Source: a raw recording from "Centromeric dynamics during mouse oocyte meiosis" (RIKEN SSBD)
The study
The collection holds confocal time-lapses of mouse oocytes in meiosis, on SUMO, PIAS ligases, Sgo2 and PP2A at centromeres, and on centromeric cohesion.

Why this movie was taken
It is one of several recordings of oocytes expressing mNeonGreen-PIAS1(dn)-CENP-C; others in the set express mNeonGreen-CENP-C without PIAS1(dn), presumably as the comparison. PIAS1(dn) is the dominant-negative C350S form of this SUMO ligase; CENP-C is a centromere protein, so the fusion is presumably meant to bring it to centromeres. Left panel: fluorescence, a maximum projection of 10 planes 2.7 µm apart, so depth is lost; green is the fusion, magenta is H2B-mCherry (chromosomes). Right panel: transmitted light, middle plane only. The field is 30 µm wide (0.068 µm per pixel in the original data). There are 59 frames, about 15 min apart, from 0 to 872.7 min; the meiotic stage at time 0 is not recorded. One frame is missing and black. Whole-field jumps are probably the microscope re-centring on the chromosomes. Images are smoothed, gamma 0.8, with one fixed contrast per channel for this movie, so a weak channel can show mostly background; bleaching is uncorrected.

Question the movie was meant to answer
In an oocyte expressing this fusion, where is the green signal over time, and how do the chromosomes behave during meiosis?

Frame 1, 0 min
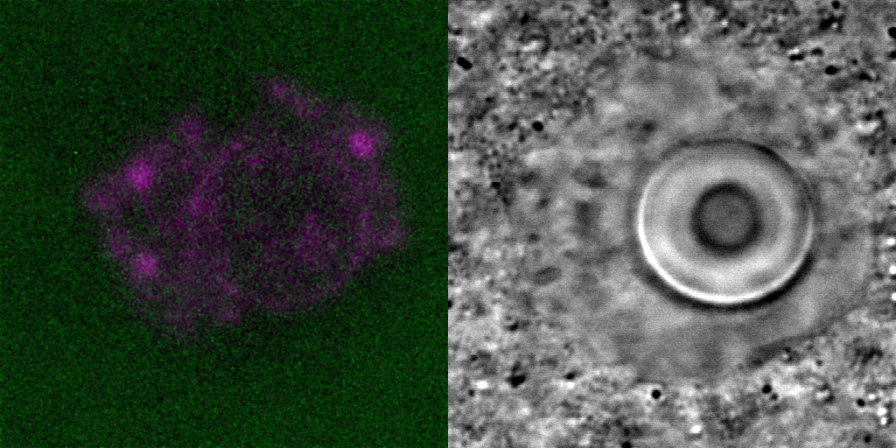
This is a fully grown mouse oocyte, arrested in or just leaving prophase I, with its homologous chromosomes still paired. Normally the nuclear envelope breaks down, chromosomes condense and a spindle forms without centrosomes. Separase then cleaves cohesin on the chromosome arms so that homologues part and a polar body forms, while Sgo2-PP2A protects centromeric cohesin and holds sister chromatids together until meiosis II (PMC5612927). SUMO ligases such as PIAS1 are candidate regulators at centromeres. The fusion should place catalytically dead PIAS1 there, probably competing with local SUMOylation, so the test is whether chromosomes still condense, align and separate properly.

The oocyte is at the germinal vesicle stage. Its nucleus excludes the granular cytoplasm, and part of its border is still traceable, so the envelope is probably largely intact. The large nucleolus, about 11 µm across with a vacuole-like centre, has not disassembled. H2B-mCherry shows diffuse chromatin, partly bordering the nucleolus, rather than condensed bivalents; the few brighter clumps near the nuclear edge are probably chromocentres, where pericentromeric heterochromatin clusters. The fusion forms no centromeric foci, and its channel is about 40% dimmer over the nucleus than over the cytoplasm, so the protein is probably kept outside the nucleus. Two other oocytes with this fusion look the same, whereas two with CENP-C alone already show nuclear foci at this stage. Part of the weak cytoplasmic signal may be autofluorescence.

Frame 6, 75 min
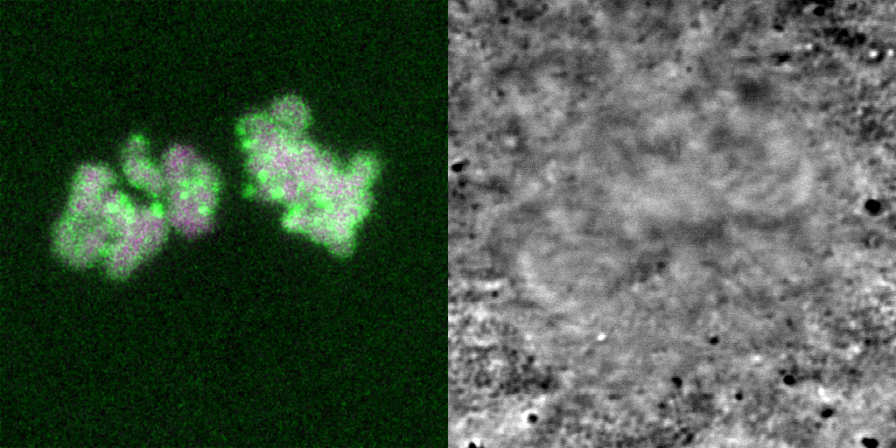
The oocyte has resumed meiosis: the nuclear envelope broke down between 30 and 45 min, presumably driven by rising CDK1 activity. The nuclear border and nucleolus were still distinct at 30 min, and both were gone by 45 min, leaving a granule-poor zone. H2B-labelled chromatin, already thickening at 30 min, compacted into blocky chromosomes that now lie in two crowded clusters. This is early prometaphase, not anaphase: homologues cannot be expected to part only about 30 to 45 min after breakdown.

The fusion first appears as small foci on the chromosomes at 45 min, probably centromeres bound through CENP-C. By 75 min the foci are brighter and the fusion also coats whole chromosomes, so its action may not be confined to centromeres. Oocytes expressing CENP-C alone also gain such a coat just after breakdown, so excess CENP-C is enough to explain it, although PIAS1 could add chromatin binding of its own. Breakdown probably let the cytoplasmic fusion reach chromatin: until 30 min the nucleus stayed darker than the cytoplasm, and by 75 min the cytoplasm has dimmed slightly. Continuing translation could contribute. Condensation, at least, is not blocked.

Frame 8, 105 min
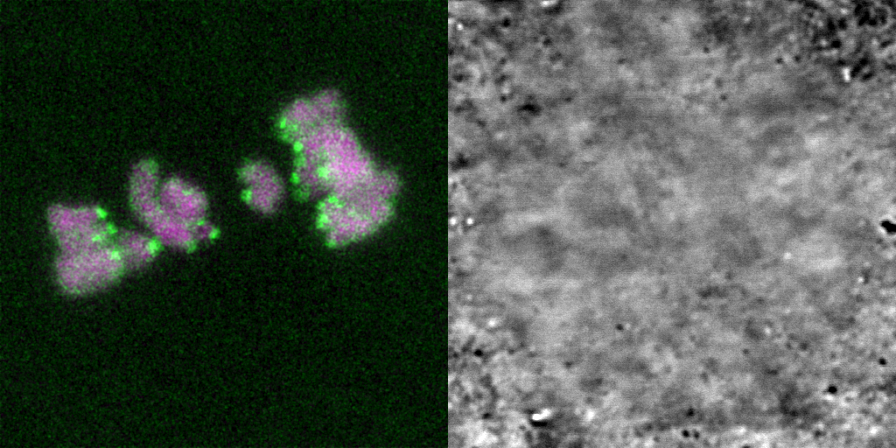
The chromosomes are individualising and turning their centromeres inward, as expected if the oocyte is building a microtubule ball between them. One H2B-labelled body, probably a bivalent, works loose from the edge of one cluster by 90 min and stands alone by 105 min. At 75 min the fusion's foci were scattered over the clusters; now many line the sides facing the middle, with the arms pointing outward. In other mouse oocytes, microtubules and chromokinesins push the telocentric chromosomes' arms outward while centromeres stay near the spindle, which probably explains this polarity. The spindle itself is unlabelled, so this is inference.

The fusion's chromosome-wide coat falls by about a third between 75 and 105 min, while its foci stay near the top of the display range. Saturation could hide some loss at the foci, so a selective release from the arms is likely but not yet proved. The coat also fades in oocytes with CENP-C alone, so the loss need not involve PIAS1; mitotic phosphorylation or spread of a limited pool are guesses. The fusion's action should become more centromeric than at 75 min, although a faint arm signal remains.

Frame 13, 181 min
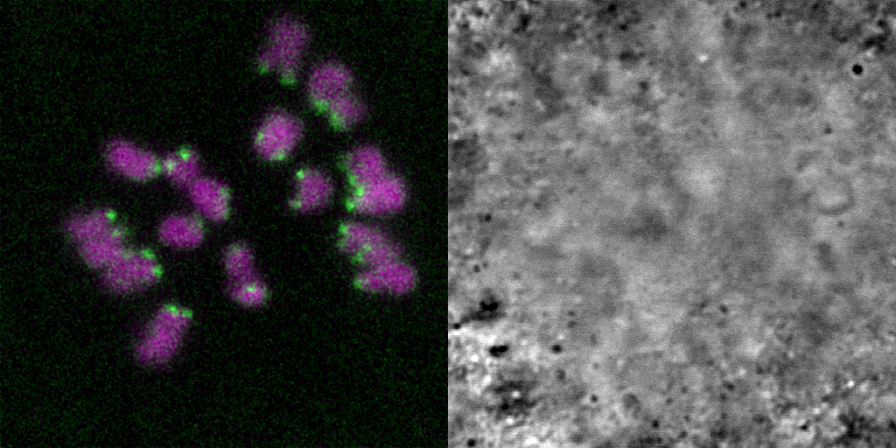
The oocyte is resolving its crowded bivalents into separate bodies and spreading them, probably over the surface of a growing microtubule ball. The two clusters loosen by 135 min. By 166 min the chromosomes form an irregular ring about 23 µm across, with several bodies inside it. In other mouse oocytes chromosomes move along the spherical spindle to the rim of the future equator, forming a prometaphase belt (PMC12457643); this is probably such a belt seen roughly end-on, although the flattened view cannot fix the spindle axis. The outer chromosomes keep fusion foci on their inward ends and arms outward, extending the polarity noted at 105 min. This remains prometaphase. A few inner bodies look elongated or two-lobed, perhaps stretched bivalents or overlapping neighbours.

The fusion keeps leaving the arms: the coat drops to less than half of its 105-min level, while the foci keep about the same brightness above their surroundings. This supports selective release rather than bleaching as the main cause. The foci look dimmer at 166-181 min partly because the coat beneath them has gone, and partly because H2B dips in the same frames, as a shift in imaging depth would cause. Individualisation and outward spreading proceed despite the fusion; alignment and cohesion remain untested.

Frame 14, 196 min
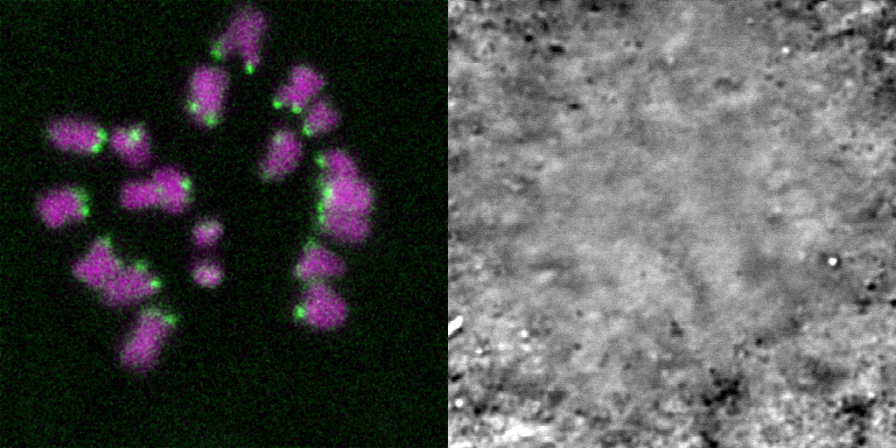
The oocyte remains in prometaphase, and its bivalents are probably starting to feel opposing forces along a belt that is still loosely ordered. The ring keeps roughly its 22-23 µm width while crowded groups at its edge resolve further into separate bodies. The V-shaped chromosome at its far edge now carries one fusion focus on each inward tip. This fits a bivalent whose two homologous centromeres are splayed toward the spindle while its arms stay joined, although overlap of two chromosomes is possible.

Inside the ring, the two-lobed body draws out into two small round masses, their centres moving from about 2.2 to 2.8 µm apart, with only faint H2B signal between them. It is probably a bivalent stretched by kinetochore pulling, the chiasma still holding. Early loss of cohesion, or two unrelated bodies, cannot be excluded. A single such pair is not anaphase.

The fusion remains mainly centromeric.

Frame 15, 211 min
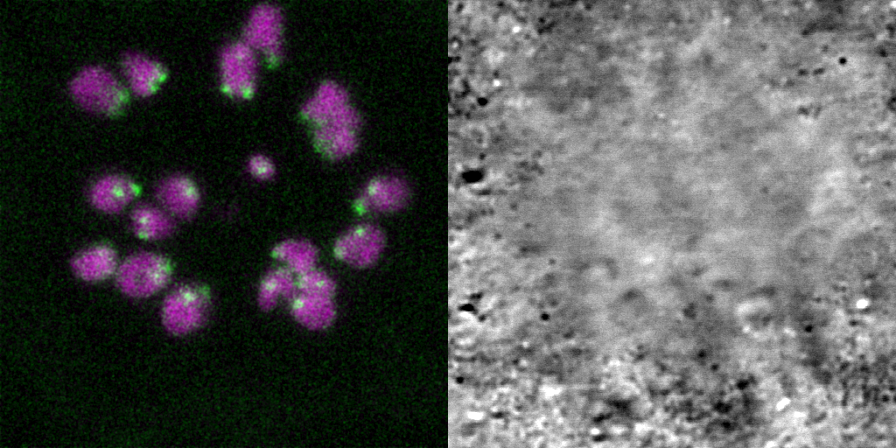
The oocyte is still in prometaphase, about 2.75 h after nuclear envelope breakdown, and its chromosomes remain on a broad ring of about 22 µm. This supports a belt around an unlabelled microtubule ball, because the ring holds its size while individual chromosomes shift and turn. Many H2B-labelled bodies now look rounder, probably bivalents turned nearer end-on, and several carry two fusion foci side by side toward the interior, as expected for two homologous centromeres. A few chromosomes stay crowded at one edge, so the belt is not yet even.

Inside the ring, only one of the two small round masses is still distinct, carrying its own fusion focus. About 3.7 µm away lies a very faint H2B patch, probably its partner now mostly between or beyond the sampled planes. If so, the two masses are about 3.7 µm apart in this view, up from 2.8 µm, and farther in depth. A strongly stretched bivalent and two separate univalents both remain possible. The other bodies show no general parting, so this is not anaphase, and the fusion remains mainly centromeric.

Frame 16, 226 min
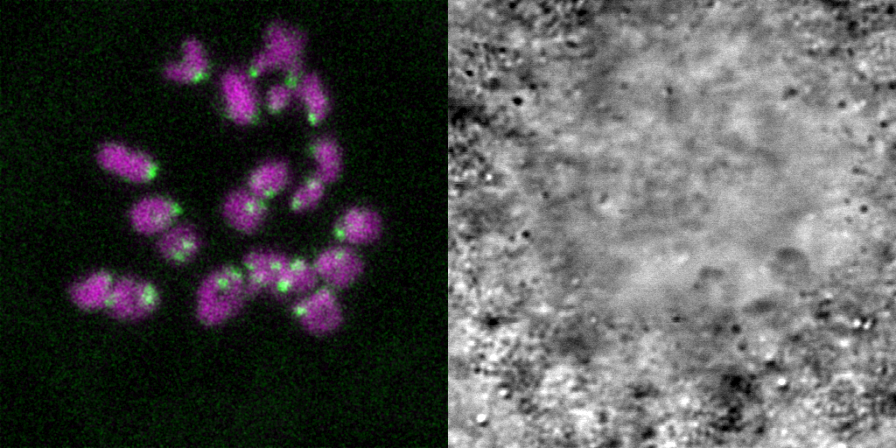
The oocyte remains in prometaphase, about 3 h after envelope breakdown, with chromosomes still repositioning and no metaphase plate. The ring narrows slightly to about 21 µm and becomes less regular. Two adjoining chromosomes now lie near its centre, where only the small mass stood at 211 min. They may have moved inward or lie over the upper or lower face of a microtubule ball, so the simple belt seen end-on is now less certain.

Most centromeres have not clearly bioriented. Several elongated chromosomes still carry fusion foci at their inward ends, with arms outward. One narrow body near the ring's inner edge has foci at both ends, about 1.7 µm apart, perhaps a small bivalent under opposing pull. A small round body with its own focus now sits in a crowded group at the edge; it may be the earlier central mass, but a 15-min gap prevents certain tracking. Univalents therefore remain possible, not shown.

The fusion stays mainly centromeric.

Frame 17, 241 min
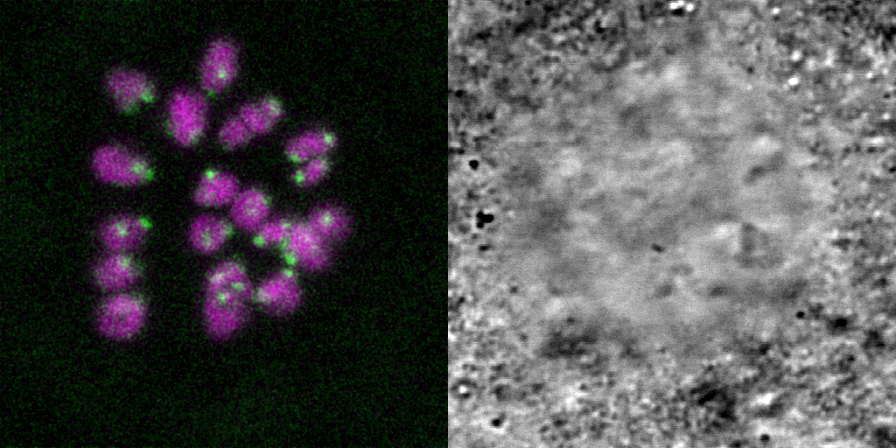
The first bivalents are probably coming under opposing pull as the unlabelled spindle starts to gain an axis, although the oocyte is still in prometaphase, about 3.25 h after envelope breakdown. The narrow body with two end foci at 226 min probably persists, now about 1.9 µm between foci. Its neighbour now also carries fusion foci at opposite ends, about 2.5 µm apart, and lies almost parallel to it. A third small body in the crowded group has a similar tilt and end foci. Biorientation along a shared axis would explain this, but overlap or coincidence could too.

The ring has given way to an uneven array, about 17 by 20 µm, with several chromosomes inside it. Many outer ones still point their centromeres inward, so alignment is incomplete. Roughly 20 H2B-labelled bodies can be separated, matching the mouse's 20 bivalents. This argues against widespread separation of homologues, though overlaps could hide a few univalents. The fusion remains mainly centromeric.

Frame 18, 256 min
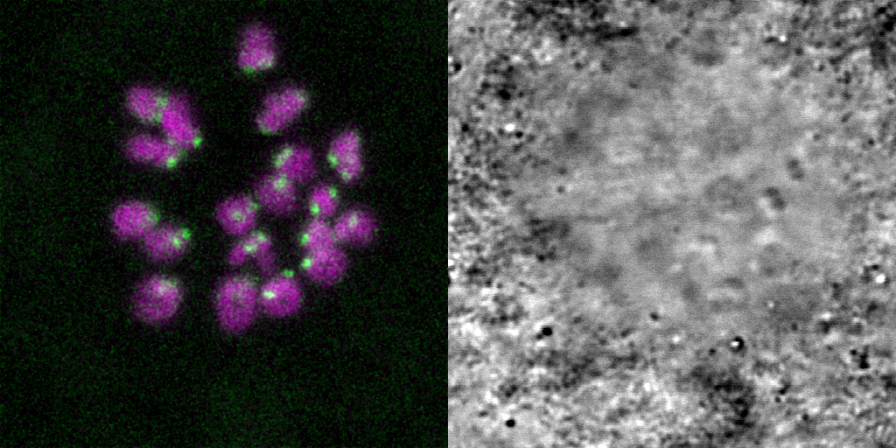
The oocyte is still in prometaphase, about 3.5 h after envelope breakdown, and its kinetochores are probably still making and losing microtubule attachments rather than settling into stable biorientation. The parallel pair from 241 min has come out of register: the larger body, if tracking is right, now has both fusion foci on its inward-facing side, about 1.5 µm apart, while its small neighbour keeps foci near opposite ends, now only about 1.3 µm apart. This weakens the 241-min suggestion of a shared spindle axis. In other mouse oocytes such attachments are corrected repeatedly for hours, so this need not reflect the fusion.

A formerly two-lobed bivalent is now a straighter rod with faint fusion signal at both ends, about 3 µm apart, perhaps newly bioriented. Three outer chromosomes have drawn together, foci mostly inward, but the array as a whole has not compacted. About 19 or 20 bodies remain distinguishable, so homologues still appear mostly joined.

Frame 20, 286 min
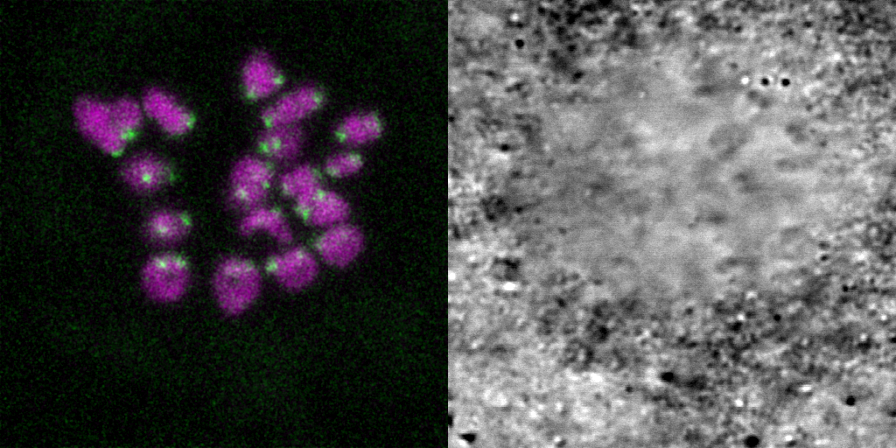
The oocyte is probably giving more bivalents two-sided attachments along a common axis, though it is still in prometaphase about 4 h after envelope breakdown. The rod flagged at 256 min keeps fusion foci at both ends, clearest from 271 min and now about 3.5 µm apart, so its biorientation looks lasting. By 286 min three nearby bodies also carry foci at opposite sides, about 2-3 µm apart and with a similar tilt. This revives the shared spindle axis that I doubted at 256 min, although the spindle is unlabelled.

Attachment remains uneven. Across a chromosome-poor gap, six or so bodies form a loose file, and several keep their foci toward the interior. The outer trio was only briefly close; one rod has now separated. The array still spans about 18 by 21 µm, with no plate. The gap is not anaphase, because it divides the bodies roughly six to a dozen and each group includes bodies with paired foci, as joined homologues would show. The fusion remains mainly centromeric.

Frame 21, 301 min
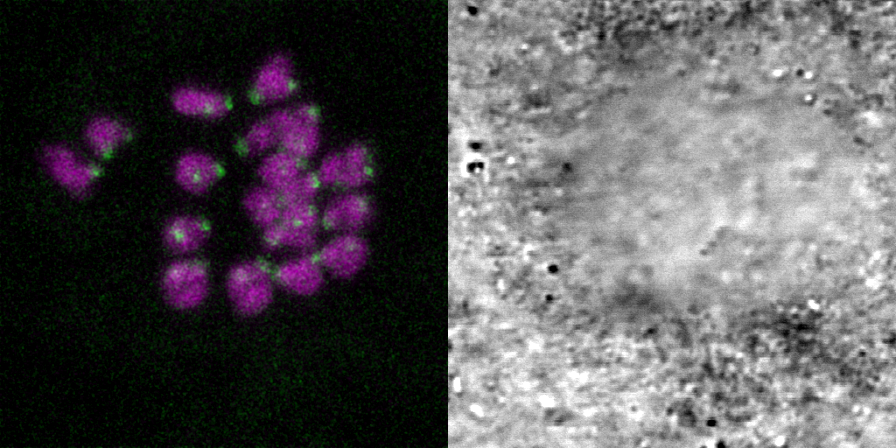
The oocyte is probably starting to gather bivalents toward a spindle equator, but congression is uneven and it remains in prometaphase, about 4.25 h after envelope breakdown. Several bodies have packed into a crowded column lying roughly across the axis inferred from the paired fusion foci. One body at its flank has end foci about 2.5 µm apart on that axis. Beside the column, two foci now lie about 5 µm apart, from either a strongly stretched bivalent or two overlapping ones.

Four chromosomes of the loose file move closer to the column, narrowing the gap in places from about 4 to under 2 µm, which supports my reading that it was not anaphase. The other two separate from each other and lag outside, centromeres facing the array. In the mid-plane they lie near or beyond the edge of the oval, granule-poor zone that probably holds the spindle, so they may lack stable two-sided attachment. An oocyte of the same set with CENP-C alone also shows stray chromosomes about 3 to 4 h after breakdown, so the lag need not come from the fusion.

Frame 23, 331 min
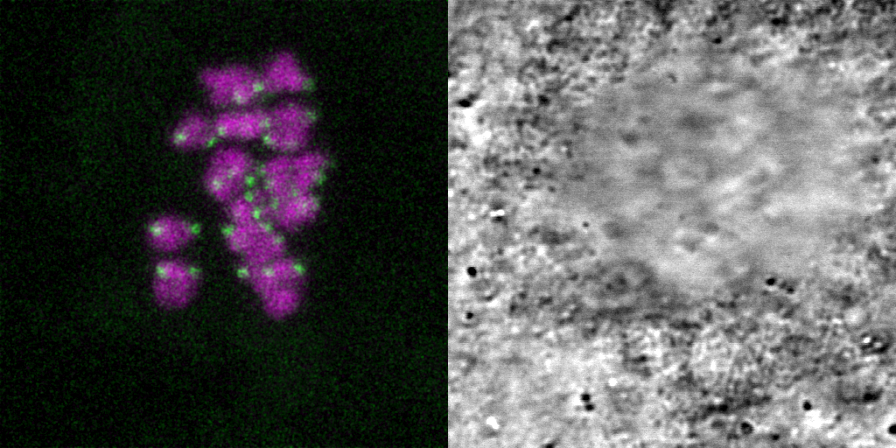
The oocyte is now gathering its bivalents toward a spindle equator, in late prometaphase about 4.75 h after envelope breakdown. The H2B-labelled array narrows from about 22 to 12 µm along the inferred spindle axis but stays about 18 µm across it, as expected if kinetochore pulling and chromokinesins drive congression. The two outlying chromosomes draw close together or overlap at 316 min. By 331 min neither remains outside, so they have probably joined the array, although they could have left the imaged depth. Any attachment defect I suspected at 301 min was therefore probably temporary.

Two other bodies still lag beside the column. Each now carries fusion foci on opposite sides, about 2-2.5 µm apart along the same axis, so they are probably bioriented before reaching the equator. Inside the column, centromeres still lie between bodies stacked two or more deep, so this is not yet a tight metaphase plate. The fusion, still mainly centromeric, has not blocked congression.

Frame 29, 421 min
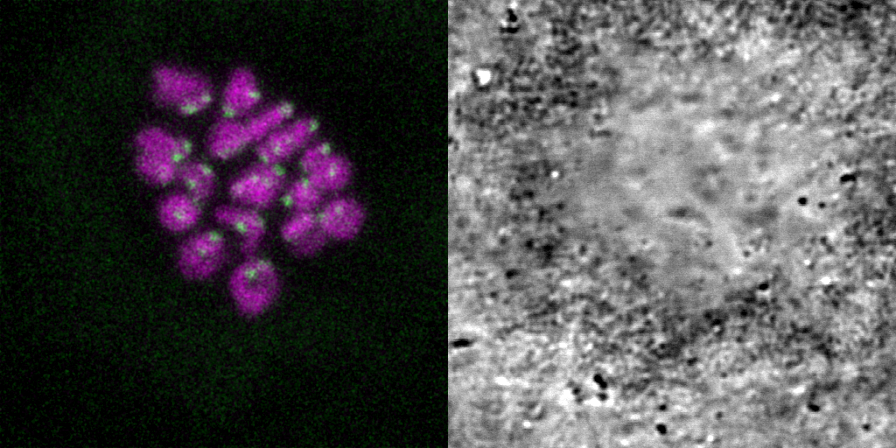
The oocyte has not tightened its plate. About 6.25 h after envelope breakdown its bivalents are probably turning with a tilting spindle. From 346 min the packed column opens, and by 421 min the H2B-labelled bodies are well separated over about 16 by 17 µm. Rods on one flank, some with fusion foci at both ends about 4 µm apart, swing together by roughly 30° between 361 and 421 min, as whole-spindle rotation would produce. On the other flank, many bodies look rounder, with foci close together or over the chromatin, as expected if bivalents point more toward the viewer.

Real loosening of alignment could coexist with this, and the projection cannot separate the two. The narrowing I credited to congression at 331 min may therefore partly have been a more edge-on view.

The spreading is not anaphase: at least 16 bodies remain distinguishable, many with paired foci, and they do not form two sets. Homologues thus appear mostly joined. The fusion remains mainly centromeric.

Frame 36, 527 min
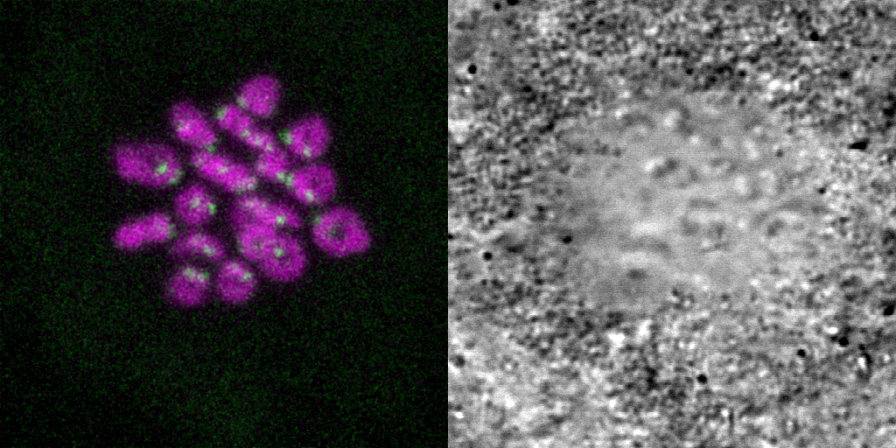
The oocyte is still holding its homologues together about 8 h after envelope breakdown, with no anaphase and no lasting tight plate. At least 16 H2B-labelled bodies remain, many with paired fusion foci. Several open into rings about 3 µm across, probably bivalents closed by two chiasmata and seen face-on, so arm cohesion appears to persist.

The inner bivalents are still turning. Between 497 and 527 min the inner rods shift to nearly the opposite tilt, while outer bodies, including a ring and a rod on opposite flanks, largely keep their places. This weakens my 421-min reading of whole-spindle rotation; local reorientation or out-of-plane tilting probably contributes.

Many outer bodies keep foci inward and arms outward, and the array spans most of the granule-poor zone, about 16 by 17 µm. Either a plate seen nearly end-on or incomplete alignment fits. This oocyte is now late: in the same set, two oocytes with this fusion parted their homologues by about 6 h after breakdown, and two with CENP-C alone by about 6 and under 8 h. The fusion alone therefore does not explain the delay, which may reflect an active spindle checkpoint. The fusion remains mainly centromeric.

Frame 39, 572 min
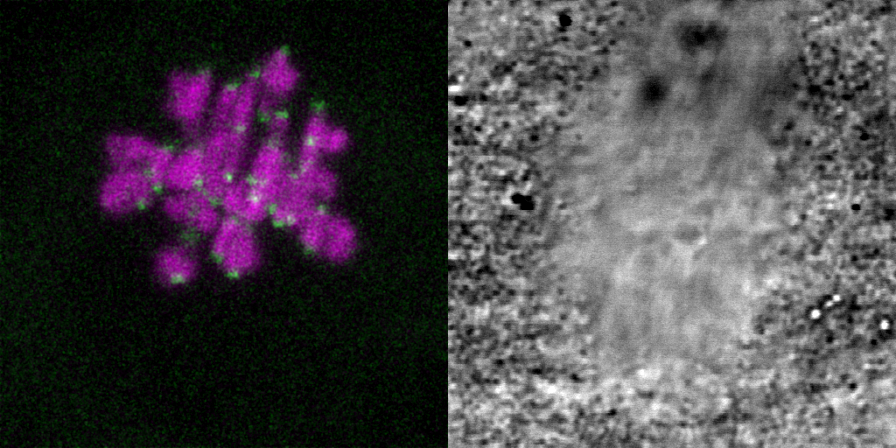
The oocyte is probably tilting its spindle from nearly end-on toward a side view, about 8.75 h after envelope breakdown. The inner rods swing together by roughly 50° between 527 and 542 min, then turn more slowly, while outer bodies largely keep their relative places. A near-vertical spindle changing tilt would do this, since a small tip redirects its projected axis. The granule-poor zone also lengthens along the new rod axis, from about 15 to over 20 µm. This favours whole-spindle tilting over the local reorientation I suggested at 527 min.

Bivalents now look narrower and longer, several with fusion foci about 4 µm or more apart, as expected under kinetochore pulling. Several outer bodies that held foci inward now carry them on their outer, probably poleward, ends.

The array still spans about 16 µm along this axis, so alignment is probably truly incomplete, though residual tilt contributes. Chromosomes still crowd the middle without two separating sets, so this is not anaphase. The fusion remains mainly centromeric.

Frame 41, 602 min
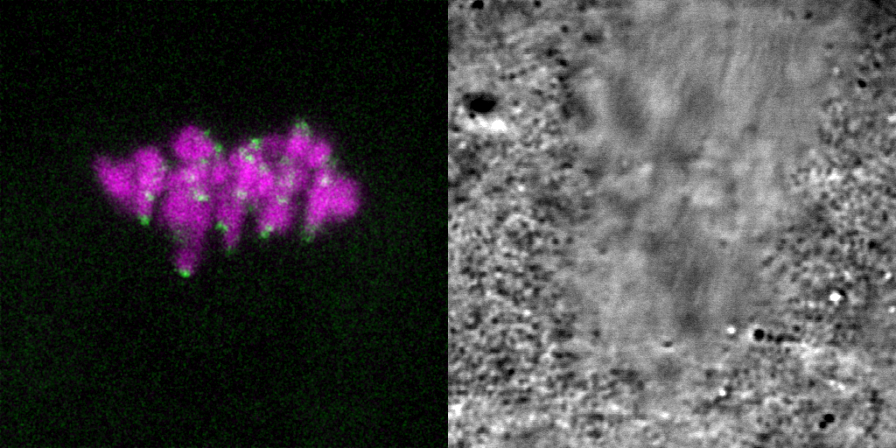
The oocyte now has its bivalents in a metaphase-like band across the spindle, about 9.25 h after envelope breakdown. The H2B-labelled array shortens along the spindle axis from about 16 to 12.5 µm by 587 min, then to about 10 µm, while staying about 17-18 µm across. Transmitted light shows fine striations in the granule-poor zone, roughly along this axis and probably spindle fibres, which supports a near side-on spindle.

That width matches the 16-17 µm array seen from 421 to 527 min, as expected for a broad disc first viewed nearly end-on. Much of the spread I called truly incomplete alignment at 572 min was therefore probably oblique viewing, though congression may also contribute.

Many fusion foci now mark the band's two faces, fitting homologous centromeres pulled toward opposite poles. One chromosome still protrudes about 2-3 µm, its centromere leading poleward. The single band shows no anaphase, and the fusion, still mainly centromeric, has not prevented alignment.

